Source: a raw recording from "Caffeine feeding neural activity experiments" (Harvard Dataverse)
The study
Five starved, tethered adult female Drosophila were imaged in 4-min trials before, during and after drinking sucrose alone (one fly) or sucrose with 8 mg/ml (one) or 40 mg/ml caffeine (three), to follow neural activity and behaviour around feeding. Trials of one fly are repeated measures; controls are pre-feeding trials and the sucrose-only fly.

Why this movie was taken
It is a post-feeding trial of high-caffeine fly 3 (40 mg/ml caffeine + 8 mg/ml sucrose), starting 9.6 min after the feeding trial began. All neurons express GCaMP6f and tdTomato. Top left: two-photon cross-section of the cervical connective, dorsal up (inferred), giant fibres at the dorsal midline; green GCaMP6f (calcium), magenta tdTomato (anatomy), not motion-corrected. Top right: motion-corrected GCaMP dF/F, black 0 or less, blue 40%, red 100%, orange 200%, yellow 300%, white 400% or more; F0 comes from this trial's dim frames, and residual motion can mimic signal, mainly at edges. Bottom: synchronised side view on an air-supported ball, head right. 243 frames, 0.986 s each (0-239.5 s), are time averages, so steps are blurred. About 0.48 µm/px across in the two-photon view.

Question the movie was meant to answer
Does activity in the connective's axons change during this trial, where and when, and how does it relate to the fly's behaviour?

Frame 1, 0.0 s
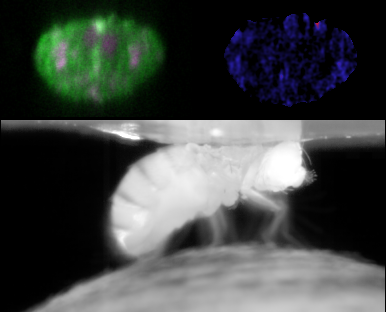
The cervical connective is the fly's neck cable. Descending axons carry brain commands through it to motor circuits in the ventral nerve cord, and ascending axons return information about limb movement and body state. In this cross-section it is a packed oval of axons, with the two giant fibres, large descending axons best known for escape, as GCaMP-poor, tdTomato-tinted profiles flanking the dorsal midline. Spikes let calcium into axons and brighten GCaMP6f, while tdTomato marks the anatomy.

The trial asks whether a large caffeine dose disturbs this traffic. Caffeine has several targets, including phosphodiesterases, ryanodine receptors and adenosine receptors. In flies fed it over days, its arousing effect needs dopamine but not the one known adenosine receptor (PMC4751479). It could therefore alter axonal calcium by changing firing or by releasing internal stores; GCaMP alone cannot separate these.

At the start, the axons are near their trial baseline: dF/F is patchy and mostly at or below about 40%, slightly stronger along the lateral flanks. The one hot spot, near 100%, sits on the dorsal edge, where residual motion can mimic activity. The fly is probably stepping, since its legs and the ball's texture are smeared within this one-second average. Its abdomen is swollen and curled down to the ball, consistent with a recent large meal.

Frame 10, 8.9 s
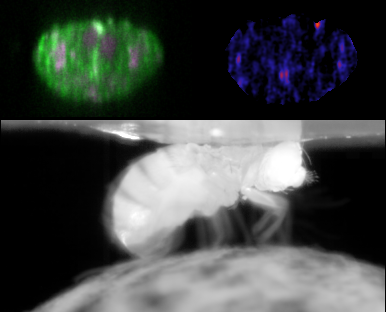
Activity in the connective comes in brief, local bursts rather than a general rise. A dorsal-midline patch beside the giant fibres and a small near-midline group in the ventral half climb together from 1.0 s and peak at 2-3 s, locally 80-95% dF/F. The patch wanes by 4.0 s and the ventral group drops at 4.9 s. The ventral group reappears at 6.9 s, dips, then returns as two adjacent spots with both lateral flanks at 8.9 s, near 80%. The ventral and flank spots lie mostly inside the tissue, so firing axons are more plausible there than at the dorsal edge.

A separate, narrow dorsal-edge profile beside the midline flares at 5.9-6.9 s, reaching about 165%. The fly is then doing something different: the ball has slowed, forward limbs are braced wide apart, and faint limb strokes appear behind the abdomen, probably the hind legs kicking or grooming. The profile may follow that posture, although motion at the edge remains possible.

Otherwise the legs step and the ball is smeared. At 8.9 s the abdomen's doubled outline shows that it moved within that second. The ventral axons could carry stepping or postural signals, but leg movement continues while they are dim, so the link is unproven. Nothing yet resembles a lasting caffeine-driven calcium rise.

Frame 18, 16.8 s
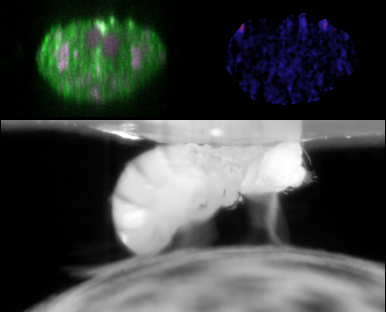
The connective's activity now splits by behaviour. While the ball is turning at 8.9-9.9 s, the ventral near-midline pair stays bright. By 11.9 s the fly has stopped walking: its middle and hind legs are planted, the ball's texture is sharp, and only the forelegs sweep a blurred fan in front of the head, probably rubbing or reaching. From 10.9 s the pair is nearly dark, and at 11.9-13.9 s it and the lateral flanks sit at baseline. Both light up again at 14.8 s, the first second in which the ball and legs blur again, and peak at 15.8 s, so these axons probably carry a walking command or limb feedback rather than a foreleg signal. In other flies, head-grooming descending axons include a medial-ventral and a lateral pair (PMC9605690); if these were the same cells, foreleg sweeping alone does not recruit them.

The match with walking is imperfect: at 16.8 s the ball and legs still move, but the pair has faded into weak, diffuse dF/F. These axons may follow starts or a particular kind of stepping. A dorsolateral-edge spot flashes to about 170% for one second at 13.9 s, within the pause. Its GCaMP more than doubles while tdTomato rises only about a tenth, favouring calcium over motion.

The abdomen extends backward during the pause and curls under again as movement resumes. The giant fibres stay dim.

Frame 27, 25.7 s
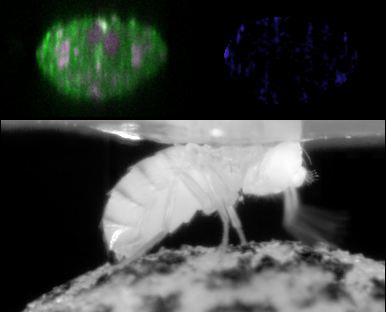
The connective repeats its walking-to-pause switch, strengthening the link between ventral axons and walking. At 17.8 s the legs step and the ball turns, yet the ventral half shows only weak, diffuse dF/F. At 18.8 s the dorsal-edge profile beside the midline dominates, reaching about 155%, with a small ventral spot near 80%; limbs are again splayed, with strokes behind the abdomen, much as at 5.9-6.9 s. The profile fades by 20.8 s as the near-midline pair stands out, staying bright through 22.8 s and joined by both lateral flanks in that last second before the fly stops. This late return weakens the idea that the pair signals only walking starts; its activity may instead vary with speed, turning, limb load or the pattern of leg use.

By 23.8 s the middle and hind legs are planted, the abdomen is extending backward and the forelegs are sweeping ahead of the head. The pair has already fallen from about 30% on average to about 5%, and by 25.7 s most of the connective is near baseline despite continued foreleg movement. Switching off within about a second suggests that these axons stop firing almost as soon as walking stops. Calcium is not accumulating across this bout, although F0 from this trial would hide any caffeine-induced shift already present.

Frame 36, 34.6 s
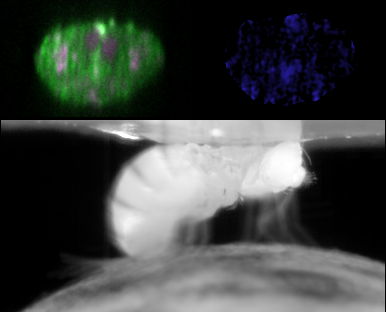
The connective leaves its quiet state as the fly resumes walking. At 27.7 s some legs have begun to blur, but the ball is still fairly crisp, the abdomen is still extended, and the interior of the connective remains near baseline. By 28.7 s all the legs appear to be stepping, the abdomen is curling under, and weak activity spreads with a ventral near-midline focus. At 29.7 s the ventral pair and both lateral flanks peak, locally at about 60-75% dF/F. The apparent delay does not favour feedback over command. The second at 27.7 s is only partly filled by movement, GCaMP6f rises with a lag, and at the 14.8 s restart the pair lit within the first second of walking. Either a descending drive that builds with full walking or limb feedback fits.

The response then falls by 33.6 s although the legs and ball still move and the abdomen stays curled, so neither walking nor posture alone sets its size. The dorsal-edge profile beside the midline follows a later course, near 110% at 30.7-31.7 s as the pair is already declining, which suggests a different group of axons. A dorsolateral-edge spot near 110% at 27.7 s is harder to judge, since motion is a concern there. A weak ventral patch returns at 34.6 s. The activity remains transient, with no caffeine-like sustained rise.

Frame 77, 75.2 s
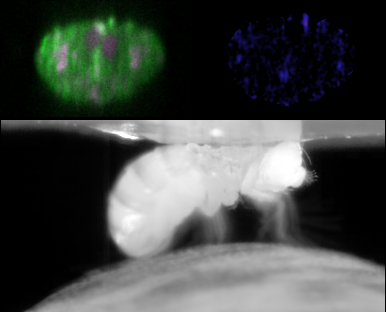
The connective keeps cycling through short bursts without building up calcium, and different axon groups take turns. The ventral near-midline pair and the lateral flanks brighten together at 38.6, 44.5, 49.5, 57.4-58.4 and 63.3-65.3 s, locally about 70% at 49.5 s, and fade between. Both fall to baseline in a pause at 59.4-62.3 s, when the ball's texture sharpens, the abdomen extends and the forelegs sweep ahead of the head. They return within the first second of renewed walking at 63.3 s.

Walking alone is not enough. At 41.6 s the ball is strongly smeared but the pair is almost dark. At 42.6-43.5 s the dorsal-edge profile beside the midline rises to about 140%; at 43.5 s at least, limbs are splayed and strokes appear behind the abdomen, as at 5.9-6.9 and 18.8 s. At 50.5-52.5 s the dorsal-midline patch beside the giant fibres reaches about 95%, with the pair weak, and the dorsal-edge profile follows at about 150% at 53.4 s. The fly is moving throughout that sequence, so these dorsal axons probably follow some feature of movement other than the one driving the pair. A dorsolateral-edge spot near 110% at 55.4 s brightens in GCaMP but not tdTomato, so it is probably calcium.

By 75.2 s, as the legs step, only faint near-midline and flank spots remain, at about 35%.

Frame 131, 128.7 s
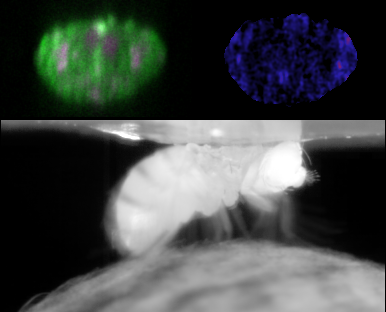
The connective keeps alternating between walking-linked activity and quiet pauses, with no sustained calcium build-up. In pauses beginning at 79.2, 91.0, 112.8 and 123.7 s the abdomen extends and the interior falls near baseline, including the inner lateral-flank axons. Only scattered edge spots persist, such as a dorsolateral one near 130% at 93.0 s.

The fly extends its proboscis in three of these pauses: at 81.2-83.1 s, with the forelegs planted, at 92.0 and 94.0 s, and at 124.7-125.7 s. Resting flies often do this spontaneously (PMC10076225), so it need not reflect the meal or caffeine. The interior stays dark meanwhile, so any axon reporting proboscis extension is not resolved here.

The ventral near-midline pair returns with walking, clearly at 85.1-90.1, 95.0-97.0, 119.8 and 128.7 s, but is nearly absent from 104.9 to 109.9 s although the legs and ball keep moving; at 106 s limbs reach behind the abdomen. At 96.0-97.0 s it is bright with the abdomen steadily curled, so abdominal movement is not required and leg pattern is the better candidate.

The dorsal-edge profile recurs in the same place at 77.2, 98.0-99.0, 102.9 and 119.8 s, reaching about 155% at 99.0 s while the pair is weaker. The recurrence makes a real axon more plausible than motion alone.

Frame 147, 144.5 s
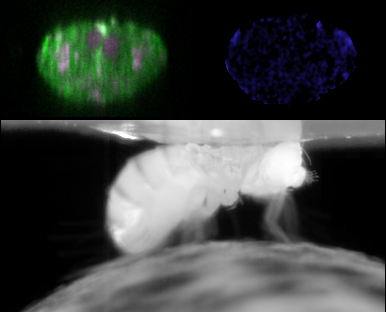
The connective shows that quiet axons are not unique to pauses. At 131.6 s the fly stands on planted middle and hind legs, with its abdomen extended, forelegs sweeping and proboscis out. The interior falls to baseline, but one dorsolateral edge nears 90%, leaving foreleg-related firing or residual motion as explanations. At 132.6 s the ball is turning but the proboscis is still out and the ventral near-midline pair is dark; at 133.6 s the abdomen has curled and the pair returns with the flanks.

From 134.6 s the fly probably steps differently: blurred limbs, likely hind legs, sweep behind the abdomen while the ball keeps turning. This could be backward walking, which recruits moonwalker descending neurons in other flies (PMC6197219), or turning, but the ball's direction is unreadable. The ventral focus gives way to diffuse signal, while the dorsal-edge profile climbs to about 145% at 135.6 s and flares again at 138.6 s beside a brighter dorsal-midline patch. By 140.5-141.5 s nearly all of it has gone despite continued movement and a curled abdomen.

At 142.5-143.5 s the strokes behind the abdomen cease, and the pair and both flanks return, locally 65-75%, before weakening at 144.5 s. The ventral axons therefore follow a particular gait more closely than stepping itself. Calcium still does not accumulate.

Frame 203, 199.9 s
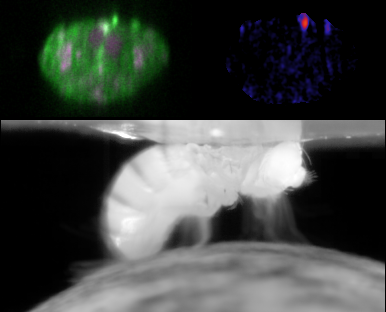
The connective carries at least two separate movement-related signals. The ventral near-midline axons are active with the flanks at 152.4, 158.3, 169.2, 174.2 and 194.0-196.9 s, when the fly mostly walks with its front femurs folded up under the head. They give way to weak, diffuse signal at 171.2, 178.1, 182.1 and 198.9-199.9 s, although the legs and ball still move; at 182.1 and 199.9 s blurred limbs again sweep behind the abdomen. This strengthens the idea that they follow a particular gait or limb loading, though walking direction remains unreadable.

The dorsal-edge profile beside the midline peaks largely out of step with them, near 145-150% at 150.4 and 161.3 s and about 130% at 199.9 s as the interior dims. Its raw GCaMP brightens far more than tdTomato, making genuine axonal calcium more likely than motion alone.

Interior activity falls during the pauses at 154.4-155.4, 165.3-167.3 and 187.0-192.0 s, as the abdomen extends and the forelegs sweep. In the first, a dorsolateral-edge profile flashes to almost 300% for one second, together with other dorsal-edge spots. Its GCaMP rises over threefold against 1.4-fold for tdTomato, so calcium probably contributes, but tissue shift may add to it. No sustained calcium rise within the trial is evident.

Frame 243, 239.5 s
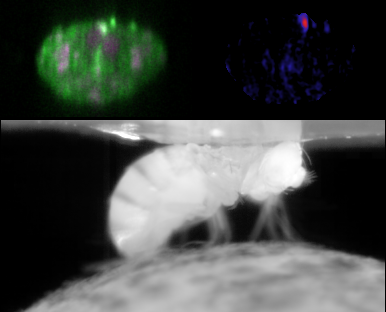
The connective ends the trial with most axons near baseline, so no sustained calcium rise emerges within these four minutes. Any shift already present at the start would be hidden by F0, and one trial cannot link the pattern to caffeine.

Abdominal extension and quiet axons now separate. In the pause at 221.7-224.7 s, with the abdomen extended and forelegs sweeping, the ventral pair and inner flanks are dark. At 210.8-211.8 and 231.6-233.6 s the abdomen is also extended, but the legs move and the pair and flanks are active, locally about 50-65%. Posture alone therefore does not silence them; leg movement is the better predictor.

The dorsal-edge profile beside the midline reaches about 165% at 202.9 s, as a hind limb swings far behind the body, and dims at 205.9-207.8 s despite continued walking. It returns at 208.8 s and peaks at 230.6 s at about 205%, its strongest flare of the trial. The proboscis probably protrudes then, but proboscis extension in earlier pauses left the profile dark, so that is unlikely to drive it. It is bright again at 238.5-239.5 s, with only a weak near-midline patch inside, as the legs move and the abdomen curls. The profile probably follows a movement feature other than stepping or posture alone, perhaps one involving the hind legs.

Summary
The cervical connective carries descending motor commands and ascending limb and body feedback, and here its axons worked in brief, local bursts. The fly alternated between walking, usually with the abdomen curled under, and about a dozen pauses on planted legs with the abdomen extended and forelegs usually sweeping (near 12, 25, 60, 81, 92, 113, 124, 131, 155, 166, 189 and 223 s). In several pauses it also extended its proboscis (81-83, 92-94, 124.7-125.7 and 131.6 s).

Ventral near-midline axons and the lateral flanks rose and fell together. They brightened during some walking (8.9, 22.8, 29.7, 63.3, 133.6, 142.5, 169.2 and 196.0 s), fell to baseline in the pauses, and were also dim in some movement (41.6, 104.9-109.9 and 140.5-141.5 s). A dorsal-edge profile beside the midline followed a different course, flaring throughout the trial (165% at 6.9, 155% at 18.8 and 99.0, 150% at 161.3 and 205% at 230.6 s). A dorsal-midline patch flared mainly at 2-3 and 50-52 s, and a dorsolateral-edge profile flashed for about a second at 13.9 and, near 300%, at 154.4 s. The giant fibres showed no clear activation. Calcium did not accumulate within the trial, although a shift already present at the start would be hidden by F0.

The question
The movie answers this partly. Activity does change, mainly in the ventral near-midline axons, the flanks and the dorsal profile. The clearest link to behaviour is that the ventral pair averages about 1% dF/F in pauses and 18% during movement, usually switching within about a second. Walking alone is not sufficient, and posture does not explain it: the pair is bright with the abdomen steadily curled (96.0 s) and extended (233.6 s). It is weaker when limbs reach behind the abdomen, so gait or limb load is the better candidate. Residual motion is unlikely to explain the pair or inner flanks, because GCaMP rises about 1.4-1.5-fold there while tdTomato changes by only 2-5%. One-second averages cannot separate command from feedback.

Nothing here can be attributed to caffeine. The sucrose-only fly and another high-caffeine fly at the same stage also show bright connectives when walking and dark ones at rest, and their walking dF/F is higher than in this fly. Each is one trial, and this fly's pre-feeding trials were not compared.

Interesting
1. The abdomen repeatedly extends in pauses. The other high-caffeine fly likewise curls it when walking and extends it at rest, whereas the sucrose-only fly keeps it mostly extended. With so few flies this may be individual posture, the meal or the drug. Proboscis extension at rest also occurs in the sucrose-only fly, and is common in resting flies (PMC10076225), so it is not a caffeine signature. Tracking abdomen and proboscis across pre-feeding and post-feeding trials would test this.

2. The ventral and flank axons may encode a gait; confidence is moderate. They resemble in position the medial-ventral and lateral descending pairs linked to head grooming in other flies (PMC9605690), yet foreleg sweeping in pauses leaves them dark. Pan-neuronal labelling cannot tell descending from ascending axons. Their activity is also accompanied by sideways tissue shifts, a reminder that position and behaviour change together. Faster imaging of sparsely labelled axons with ball tracking would separate forward from backward walking and command from feedback.

3. The dorsal profile is largely independent of the ventral pair and recurs in every minute of the trial, often when limbs are splayed or stroke behind the abdomen. It may be a distinct neuron class; confidence is moderate that it is real calcium, since GCaMP more than doubles while tdTomato rises about 17%, but low for the hind-leg link. Hind-leg tracking with cell-type-specific imaging could identify its drive.

